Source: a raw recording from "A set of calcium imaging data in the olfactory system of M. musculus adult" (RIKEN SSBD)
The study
In vivo two-photon GCaMP imaging of the adult mouse olfactory system (sensory neuron cell bodies, their axon terminals in glomeruli, mitral/tufted cells), comparing activity during nasal airflow and during odors at several dilutions.

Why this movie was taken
It is one of many trials in this collection; most are narrow strips scanned at about 28 Hz to follow single sniff cycles. Here a living, tracheotomized mouse gets octylamine 1:100 (inferred from the file label) for 12 s, with artificial sniffing, one cycle per 0.6 s (inferred). GCaMP3 reports calcium in mitral/tufted cells of the olfactory bulb, probably dendrites in glomeruli (inferred). The mouse line is not given. Both panels show the same 171 x 32 µm strip, 0.66 µm per pixel. Top: fluorescence, gray. Bottom: dF/F against the mean of 48-53 s; black no change, red to yellow to white increase, blue to cyan decrease. Frames are 0.103 s apart, each the mean of 3 scans, covering 48.0-75.8 s of an 81 s recording. Stimulus times were not recorded; onset is estimated at about 55 s. There is no breathing trace and no motion or bleaching correction; the detector offset is not subtracted, and dF/F is blurred by 4 µm.

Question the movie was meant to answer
Does mitral/tufted cell calcium change around the odor exposure or with the sniff cycle, and if so where, when and in which direction?

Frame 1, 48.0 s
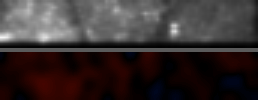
Mitral and tufted cells, the bulb's output neurons, are sitting near resting calcium here, before the estimated odor onset. The strip probably crosses the dendritic tufts of two or three neighbouring glomeruli: patches of fine, uneven GCaMP3 fluorescence, each roughly 50-60 µm wide, are parted by dark oblique gaps that could be periglomerular cell bodies or unlabelled processes. The compact bright spot beside the second gap may be a thick dendrite or a small soma. Differences in resting brightness probably reflect labelling density and depth as much as calcium.

In the mouse, the axons of sensory neurons expressing one receptor converge on a glomerulus and release glutamate onto these tufts. The resulting depolarization admits calcium through voltage-gated channels and NMDA receptors, while periglomerular and granule cells can suppress it. Airflow alone can also drive the cells, since many sensory neurons are mechanosensitive.

Octylamine therefore tests which glomeruli are excited, inhibited or left alone, and whether calcium follows each 0.6 s sniff. At present dF/F is near zero, with a faint rise in the brightest territory and slight dips near and beyond the second gap. These could be spontaneous or sniff-linked activity, or just noise; one frame inside the baseline window cannot tell.

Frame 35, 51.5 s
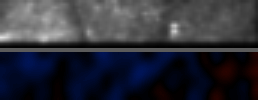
The mitral/tufted tufts of the brightest and middle glomeruli are pulsing with the sniff before any odor should have arrived. GCaMP3 rises and falls in both about every 0.6 s, by roughly 5% either way, with shared crests near 49.9 and 51.1 s; the third territory scarcely takes part. Airflow itself probably drives this: in anesthetized mice, sensory terminals and bulb output neurons lock to the sniff without odor, partly through mechanosensation (PMC7378796). Movement is a weaker explanation, since the compact spot by the second gap hardly changes.

The brightest glomerulus added one larger pulse, about 18% at 48.6 s, strongest in two patches of fine dendrites, stopping at the first gap and gone by 49.0 s. It falls on the beat, so it may be a strong airflow volley or a tufted-cell burst triggered by one; in other work, gap junctions and glutamate spillover let tufts of one glomerulus fire together.

The same tufts then missed a beat and dipped most at 50.8 s, while the middle ones still pulsed at 50.5 s. By 51.5 s both are in a trough. The baseline mean includes the large pulse, so quiet tufts can read as negative.

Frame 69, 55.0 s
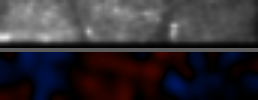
The middle glomerulus's mitral/tufted tufts may be starting to take in calcium at 55.0 s, just as octylamine is estimated to arrive. A weak GCaMP3 rise, about 5%, spans most of their territory and largely stops at its two gaps, while the brightest glomerulus is still slightly low. If it persists, the simplest reading is sensory axons of one receptor type exciting their own glomerulus. But it is a single faint frame, no larger than an airflow pulse, and a small tissue shift could also contribute.

Until then both glomeruli kept their weak 0.6 s airflow pulses, with crests in the brightest at 51.7 s (9%), 52.9 and 53.6 s and in the middle one near 53.0 s. Between crests the brightest tufts fell below baseline, and around 54.3-54.4 s both territories reached their lowest point, 11-14% down, with only a slight dip beyond the second gap. A missed or weak airflow volley, or inhibition reaching both glomeruli, could produce that shared trough. The third territory follows no clear rhythm, so its airflow drive is weak or absent.

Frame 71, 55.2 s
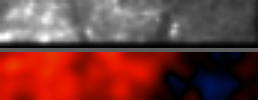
The mitral/tufted tufts of two neighbouring glomeruli are now filling with calcium, probably because the first octylamine-laden sniff has reached the nose and sensory axons are releasing glutamate onto them. The middle glomerulus led: its faint rise at 55.0 s strengthened at 55.1 s, which makes a real onset more likely than the tissue shift I considered. The brightest glomerulus went from slightly below baseline to a clear rise at 55.1 s and overtook it by 55.2 s, as its fine dendrites brightened in place.

The two probably receive axons carrying different receptors, so the roughly 0.1 s lag could reflect receptor sensitivity or local inhibition, though it is only one frame. Unlike the earlier burst, this rise is shared. The weaker signal at the first gap fits a border between them.

The far territory beyond the second gap shows only its usual flicker, so it is either not excited or too weakly labelled to tell. A single rise cannot yet separate sustained odor drive from one sniff's response.

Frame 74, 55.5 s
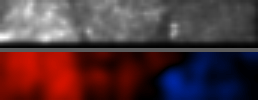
The tufts of both glomeruli are now clearing the calcium they just took in, so drive onto them fell after a brief volley. The middle glomerulus, which led the rise, also turned first: its GCaMP3 signal was already falling at 55.3 s and is close to baseline by 55.5 s. The brightest glomerulus peaked at 55.3 s, chiefly in its fine dendrites, and is still clearly raised. Stronger or longer sensory input, or weaker periglomerular inhibition, could keep it active longer.

The middle glomerulus's pulse, about 0.5 s long, would fit one 0.6 s sniff, with calcium pumps and buffers restoring rest as glutamate release ebbs. GCaMP3 is slow, so firing probably stopped before the signal fell. Without a repeat, a shared spontaneous burst remains possible.

Beyond the second gap, calcium has slipped below baseline over successive frames, most beside the gap. That could be lateral inhibition from the active neighbours, but the nearby compact spot also changed shape, so movement or focus drift may contribute.

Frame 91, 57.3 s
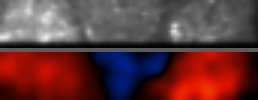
The mitral/tufted tufts beyond the second gap have abruptly joined in. Their calcium stayed about 5% low until 56.3 s, was near baseline by 56.8-57.0 s and is up by about a third at 57.3 s. Fine dendrites now stand out around a darker centre, so this is a labelled third glomerulus that had been quiet. Its lag of about 2 s could reflect a less sensitive receptor waiting for octylamine to build up, release from inhibition, or a spontaneous burst.

The brightest glomerulus's tufts reload with every sniff. GCaMP3 crests at 55.9, 56.5 and 57.1 s, reaching 39-49%, with troughs near 24% at 56.2 and 56.8 s. A 0.6 s rhythm riding on a raised level is what repeated odor volleys would give: each sniff brings fresh glutamate before the last calcium load has cleared.

The middle glomerulus took the same volleys at 55.9 and 56.5 s, but ever more weakly, and is now about 6% below baseline. Adaptation could shrink its response, but a fall below baseline suggests short-axon or periglomerular inhibition; movement is less likely, since the dendritic pattern stays in place.

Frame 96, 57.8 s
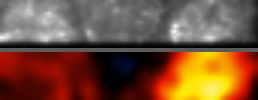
The mitral/tufted tufts of the third glomerulus are taking in calcium faster than they can clear it, making it the most strongly responding territory: their GCaMP3 signal goes from about 32% to 93% above baseline in 0.5 s. It climbs through nearly a whole 0.6 s cycle with only a brief slowing at 57.5 s, strongest in the fine dendrites below the darker centre. This already outlasts a single airflow pulse, so sustained octylamine drive is now likelier than a spontaneous event. Steady glutamate release, recurrent excitation between tufts and slow GCaMP3 decay could together hide most sniff-by-sniff steps. The darker centre rises less, perhaps because it holds a weakly labelled cell or axon-rich core.

The brightest glomerulus dipped at 57.4-57.5 s and peaked again at 57.6-57.7 s, on the beat of its crests at 55.9, 56.5 and 57.1 s, which supports sniff pacing; this pulse was its weakest so far.

The middle glomerulus stayed low until 57.5 s, then returned to baseline with a small pulse at 57.7 s. Inhibition may be easing, or sniff input may be breaking through, but out-of-focus light from active neighbours could contribute.

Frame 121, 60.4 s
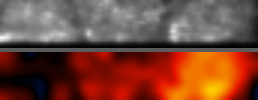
The third glomerulus's mitral/tufted tufts passed their peak and are now stepping down with each sniff, although octylamine should still be flowing if the onset estimate is right. Their GCaMP3 signal reached about 145% above baseline near 58.5 s, then crested lower at 59.1, 59.7 and 60.3 s (133, 107 and 80%), with deepening troughs between. Each volley therefore still loads calcium, but less than the one before. Receptor adaptation, reduced glutamate release or growing periglomerular inhibition could shrink them.

The brightest glomerulus keeps the same 0.6 s beat, cresting at 58.3, 58.9 and 59.5 s near 40%, then only 20% at 60.0 s, and is near baseline in a trough at 60.4 s. Its crests come about 0.2 s before the third's. Different receptor latencies or local inhibition could separate two glomeruli served by one sniff; a shared tissue movement should move them together.

The middle glomerulus lost its dip by about 58 s and has crept up to around 20%, with little rhythm of its own. Inhibition has probably lifted, or slow excitation has overtaken it, though light from the bright third glomerulus may add to the rise.

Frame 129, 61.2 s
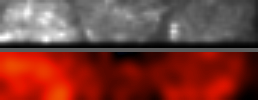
The mitral/tufted tufts go on loading and clearing calcium once per sniff, with the glomeruli out of step. In the brightest glomerulus, GCaMP3 rose from 4% at 60.4 s to 37% by 60.7 s, decayed to 19% at 61.0 s and was back at 37% by 61.2 s. Rises 0.6 s apart fit a fresh volley of octylamine-driven glutamate each cycle.

The third glomerulus's tufts bottomed at 60.6 s, crested at 60.9 s, then fell to a weak 25% by 61.2 s. That crest is lower than the last, so their response keeps eroding in sniff-sized steps, probably through adaptation or inhibition.

The middle glomerulus now shows a weak cycle too, but reversed: it is low at 60.7 s and again at 61.2 s, when the brightest is high, and crests at 61.0 s as the brightest empties. Yet its first pulses, at 55.2, 55.9 and 56.5 s, came with the brightest glomerulus's. A glomerulus that changes its place in the sniff cycle is more easily explained by a changed balance of excitation and inhibition than by tissue movement, although small focus shifts could still alter the size of each swing.

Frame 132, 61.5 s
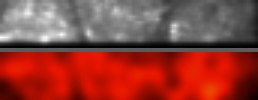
All three glomeruli's mitral/tufted tufts have refilled with calcium in turn within one sniff. GCaMP3 in the brightest glomerulus peaks at 61.3 s at about 42%, the third crests at 61.4-61.5 s near 39%, and the middle one, lowest at 61.3 s, jumps across its whole territory to 32% at 61.5 s as the brightest falls. The third's crest comes about 0.6 s after its last one and is again lower, so its volleys continue while their size shrinks.

If each octylamine sniff sends one volley, such staggering could reflect different receptor latencies, with periglomerular inhibition delaying the middle tufts. Their excitation now arrives about half a cycle after the brightest glomerulus's, although both answered the first odor sniffs almost together.

The brightest glomerulus has lost about a third of its signal in 0.2 s. That is quick but possible for the indicator: GCaMP3 transients in beating heart cells decay in about 0.2 s (PMC4630588). Fine dendrites stand out more sharply in the middle territory as it rises, as expected if the best-labelled dendrites take up most calcium; a slight focus shift could add to this.

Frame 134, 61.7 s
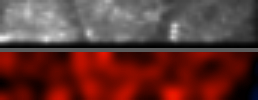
The mitral/tufted tufts of all three glomeruli are now losing calcium together, as expected in the gap between octylamine volleys, when glutamate release ebbs and pumps and buffers catch up. The third glomerulus falls furthest, from 37% to 15% in 0.2 s, with its darker centre back near baseline. The brightest continues the fall it began earlier, to about 12%, while the middle one, last to peak, keeps the most signal at 20%. The tufts therefore peaked in turn but share this falling phase, so the opposition between the brightest and middle glomeruli is only partial.

The third's drop is near the fastest GCaMP3 can report, since its transients in beating heart cells take about 0.2 s to decay (PMC4630588). Calcium entry must therefore have nearly stopped, and a small focus shift may add a little. The compact spot beside the second gap holds its signal while the surrounding dendrites dim, as would a thicker process that clears calcium slowly, though slight movement there is possible too. If sniffs set the pace, the brightest tufts should refill near 61.9 s.

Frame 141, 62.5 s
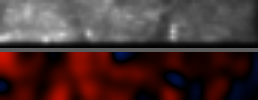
The mitral/tufted tufts of the brightest glomerulus refilled with calcium on schedule, peaking at 61.9 s. The third followed at about 62.0 s and the middle one at 62.2 s, so the order of the last cycle repeated, each glomerulus close to 0.6 s after its previous crest. A fixed order fits one octylamine volley per sniff reaching glomeruli with different receptor latencies or local inhibition.

The volleys are weakening in both early responders: the brightest crests at 20% instead of 42%, with its next pulse only 9% at 62.5 s, and the third at 22% instead of 39%. The middle glomerulus holds up better, at 26%. Since odor should still be flowing, adaptation or growing inhibition is probably winning in the first two, and does not touch every glomerulus equally.

Focus shifts could exaggerate the alternation, because dendrites look crisper in whichever territory is active. They are a poor full explanation: a movement should carry neighbouring tissue together, yet the three territories swing at different moments with borders at the two gaps.

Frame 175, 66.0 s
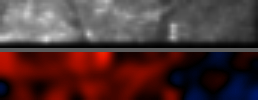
The middle glomerulus's mitral/tufted tufts now follow the sniff most faithfully, while the third glomerulus has stopped responding although octylamine should still be flowing. In the middle territory GCaMP3 rises 15-20% and falls back almost to baseline every 0.6 s, with crests at 62.8, 63.4, 64.0, 64.6, 65.3 and 65.8 s. Such full emptying between crests suggests brief glutamate volleys with little sustained drive.

The third glomerulus settles within a few percent of baseline from about 63 s, so its decline was not just a sniff trough. Faint ripples of a few percent remain, so input may continue below what drives the tufts strongly. Receptor adaptation or growing inhibition could hold them down.

The brightest glomerulus can still be driven, but no longer on every sniff. It fills strongly at 63.1 s (37%) and 63.7 s (28%), then misses about three beats while sinking to 11% below baseline by 65.3 s, and recovers with a 12% pulse at 66.0 s. This looks like a burst followed by inhibition. The middle tufts keep pulsing throughout, so the silence is not a failure of airflow or a whole-field focus shift.

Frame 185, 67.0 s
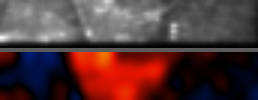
The middle glomerulus's mitral/tufted tufts have just taken in a larger pulse of calcium than any in the preceding seconds, while the brightest glomerulus has gone quiet. They had kept their sniff beat, cresting at 66.4 s (20%) between troughs near baseline at 66.2 and 66.7 s. GCaMP3 then jumps from 22% at 66.9 s to 33% at 67.0 s, on the next beat. The process near the first gap rises each time with the middle tufts, so it probably belongs to them.

The surge fills the territory between both gaps and leaves the neighbours at baseline, so the excitation is confined to this glomerulus. If octylamine began near 55 s, it should end about now, so this could be an offset response, in the sensory axons or as a rebound when inhibition lifts; mitral cells occasionally show off-responses in other work (PMC4219419). One strong sniff volley is equally possible so far.

The brightest tufts slipped to or just below baseline by 66.5 s and the third stayed near it. The middle dendrites also stand out more abruptly, as calcium entry into them would produce; persistence beyond one cycle would separate a sustained response from a single pulse.

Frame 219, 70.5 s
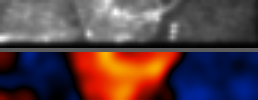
The middle glomerulus's mitral/tufted tufts are sustaining a large calcium response that began as octylamine was estimated to end. Their GCaMP3 signal climbed past 70% by 67.5 s, peaked near 83% at 68.2 s and is still about 50% up at 70.5 s. A single sniff volley, which I allowed at 67.0 s, is now unlikely, and a brief movement cannot explain over 3 s of signal in a stable dendritic pattern.

Crests at 67.6, 68.2, 68.8, 69.4 and 70.0 s ride on it, swinging about 10% from crest to trough, so each sniff still adds a volley and the tufts kept firing. Rebound after inhibition is one explanation for the raised level; an off-response in the sensory axons, or late odor if the timing estimate is wrong, are others. Recurrent excitation could prolong any of these. Coarse dendrites rise most, and the response ends at both gaps.

The brightest glomerulus stays near baseline and has almost lost its sniff pulses. The third sinks steadily to about 10% below baseline, starting as the middle one surges. Its level had been flat before the odor, so bleaching is a weak explanation; lateral inhibition or suppression after its own response is likelier, and drift remains possible.

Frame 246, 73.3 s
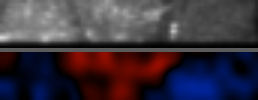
The middle glomerulus's mitral/tufted tufts are steadily clearing their long calcium load, so the drive that outlasted the estimated end of octylamine is running down. The fall is a descending series of sniff pulses: GCaMP3 crests at 71.2, 71.8, 72.4 and 73.0 s at about 51, 39, 37 and 31%, with troughs sinking from 33% at 70.9 s to 12% at 73.3 s. Each sniff still re-excites the tufts, but from a lower level. Lingering odor, airflow alone or waning recurrent excitation could supply this. Coarse dendrites stay most active to the end.

The brightest glomerulus fired one isolated pulse, rising from baseline at 71.9 s to 22% at 72.2 s and gone by 72.5 s. It crested while the middle glomerulus was in a trough, and stopped at the first gap, so this is its own event, like the pre-odor pulse at 48.6 s: a strong airflow volley or a tufted-cell burst.

The third stays 9-13% low, lowest between about 70.7 and 71.9 s, then barely easing even as the middle declines. That weakens lateral inhibition from the middle glomerulus; slow after-suppression fits better, and bleaching alone would not ease.

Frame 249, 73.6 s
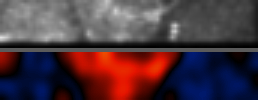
The middle glomerulus's mitral/tufted tufts are loading calcium again with the next sniff. GCaMP3 climbs from 12% at 73.3 s through 15 and 25% to 29% at 73.6 s, most in the same coarse dendrites that stayed active longest, including the process bordering the second gap. Those dendrites roughly double their signal while the rest of the territory rises far less. That recurrence suggests the same tufts are being re-excited.

A rise over about 0.3 s is the loading half of one 0.6 s cycle, and its crest falls one beat after the one at 73.0 s and nearly as high. With octylamine estimated to have ended, the volleys could be carried by lingering odor or by airflow itself, which already paced these tufts before the odor.

The brightest glomerulus stays slightly low except at its far edge and shows no matching rise, so the drive is not shared. Its dendrites look softer as the middle ones sharpen, as their opposite calcium changes would cause, though a slight focus shift could add to the contrast. The third glomerulus stays about 9% low with no sign of deepening, which argues against strong inhibition from its active neighbour.

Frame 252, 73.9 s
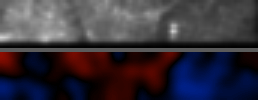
The middle glomerulus's mitral/tufted tufts are shedding the calcium they just loaded, completing a rise and fall between low points at 73.3 and 73.9 s. That spacing is one 0.6 s cycle and continues the same beat, so the tufts are still paced by artificial sniffing, through lingering octylamine or airflow itself. Their GCaMP3 signal falls at every step, from 29% to 5% in 0.3 s, lower than the trough before it, so the level beneath the pulses is still sinking. The coarse process bordering the second gap holds on longest, to 73.8 s, perhaps because thicker dendrites clear calcium more slowly.

Such a fall is fast but within reach of GCaMP3, whose transients in beating heart cells decay in about 0.2 s (PMC4630588). Calcium entry must therefore nearly stop between volleys.

The brightest tufts stay around baseline, a few percent higher at 73.8-73.9 s than at 73.5 s, in the opposite phase to the middle ones. The third stays about 9% below baseline as the middle quiets; if its neighbour's activity were holding it down, it should have begun to recover.

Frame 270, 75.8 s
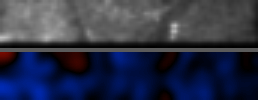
The middle glomerulus's mitral/tufted tufts are returning to rest while their signal still swings with each sniff. GCaMP3 crests at 74.2, 74.8 and 75.4 s, 0.6 s apart, and is low between. Each crest is weaker (18, 14, then 7%) and each trough deeper, until the tufts are about 8% below baseline at 75.8 s. The long drive is therefore running down beneath an almost unchanged sniff pulse. Fading octylamine, adaptation or waning recurrent excitation could each lower the level.

Because the pulses persist as the level falls, airflow may be all that still drives them, as before the odor. Yet they now come about half a cycle later than the airflow pulses before the odor did, measured against the brightest glomerulus's own weak cycle, so the balance of excitation and inhibition has not fully reset. The middle dendrites brighten and dim together at each beat and the third territory shows almost no rhythm, which makes a whole-field movement a minor contributor.

By the end most of all three glomeruli read 7-10% low. Shared after-suppression is possible, and drift could add to it. The third has risen a little from its lowest point, which simple bleaching would not produce.

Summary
In the olfactory bulb, sensory axons release glutamate onto mitral/tufted dendrites within glomeruli, and local interneurons limit the response. The strip probably crosses three glomeruli, whose GCaMP3 signals reported different programs over a 0.6 s sniff rhythm. Before the estimated octylamine onset, the brightest and middle glomeruli pulsed weakly together with each sniff, with one larger pulse in the brightest (48.6 s). At 55.0-55.3 s both loaded calcium; the middle one faded with each sniff and read below baseline by 57.3 s. The third joined about 2 s late, peaked near 58.5 s at about 145%, stepped down sniff by sniff and was at rest by about 63 s, before the estimated offset, suggesting adaptation or growing inhibition. The brightest pulsed until about 64 s, then went quiet apart from single pulses at 66.0 and 72.2 s. The middle glomerulus surged at 66.8-67.0 s, near the estimated offset, peaked at 68.2 s at about 83% and declined over several seconds, still pulsing with every sniff. The third sank about 10% below baseline from the moment of that surge, and by 75.8 s most tufts read slightly low.

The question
Yes to both parts. Calcium changes around the odor by glomerulus: the brightest and third rise early (55.3, 58.5 s), while the middle rises briefly, dips at 57.3 s and rises most late (68.2 s). Stimulus times are missing here, but three other trials of this field repeat the sequence. In all four the third follows the brightest's onset by about 2.0-2.1 s and the middle's surge follows it by 11.8-12.0 s, matching the 12 s exposure, and all three events shift together when onset is later. Octylamine therefore very probably caused them.

Sniff-cycle modulation is clear in the brightest and middle glomeruli even before odor, and in the third almost only while it responds. From about 60 s the brightest crests first, the third about 0.2 s later and the middle about 0.3 s later, although the middle began in step with the brightest. There is no breathing trace, and focus shifts may enlarge the swings, but distinct phases with borders at the gaps argue against movement as the main cause. The small decreases are less certain; the third's late undershoot recurs in the other trials at the same point, so bleaching is unlikely.

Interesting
First, the middle glomerulus has a large response at odor offset. It could be rebound from inhibition or a sensory off-response; late odor is less likely given its fixed 12 s delay. I am confident of the rise and its timing, not of its cause. Recording odor with a photoionization detector, varying its duration and imaging sensory terminals would separate these.

Second, the third glomerulus starts late and stops early. Its receptor may be less sensitive and adapt, or inhibition may shape both ends. I am sure of the timing and unsure of the mechanism. Octylamine dilution series, terminal imaging and local GABA receptor block would help.

Third, the middle glomerulus changes its place in the sniff cycle, from in step with the brightest glomerulus to about half a cycle later, and keeps the new phase after the odor. My confidence in the shift is fairly high, because the other trials show it too, but its cause is open: changed sensory timing, or inhibition early in the cycle. Changing the sniff rate, switching to odorless air and adding a calcium-insensitive marker and a breathing trace would test it.

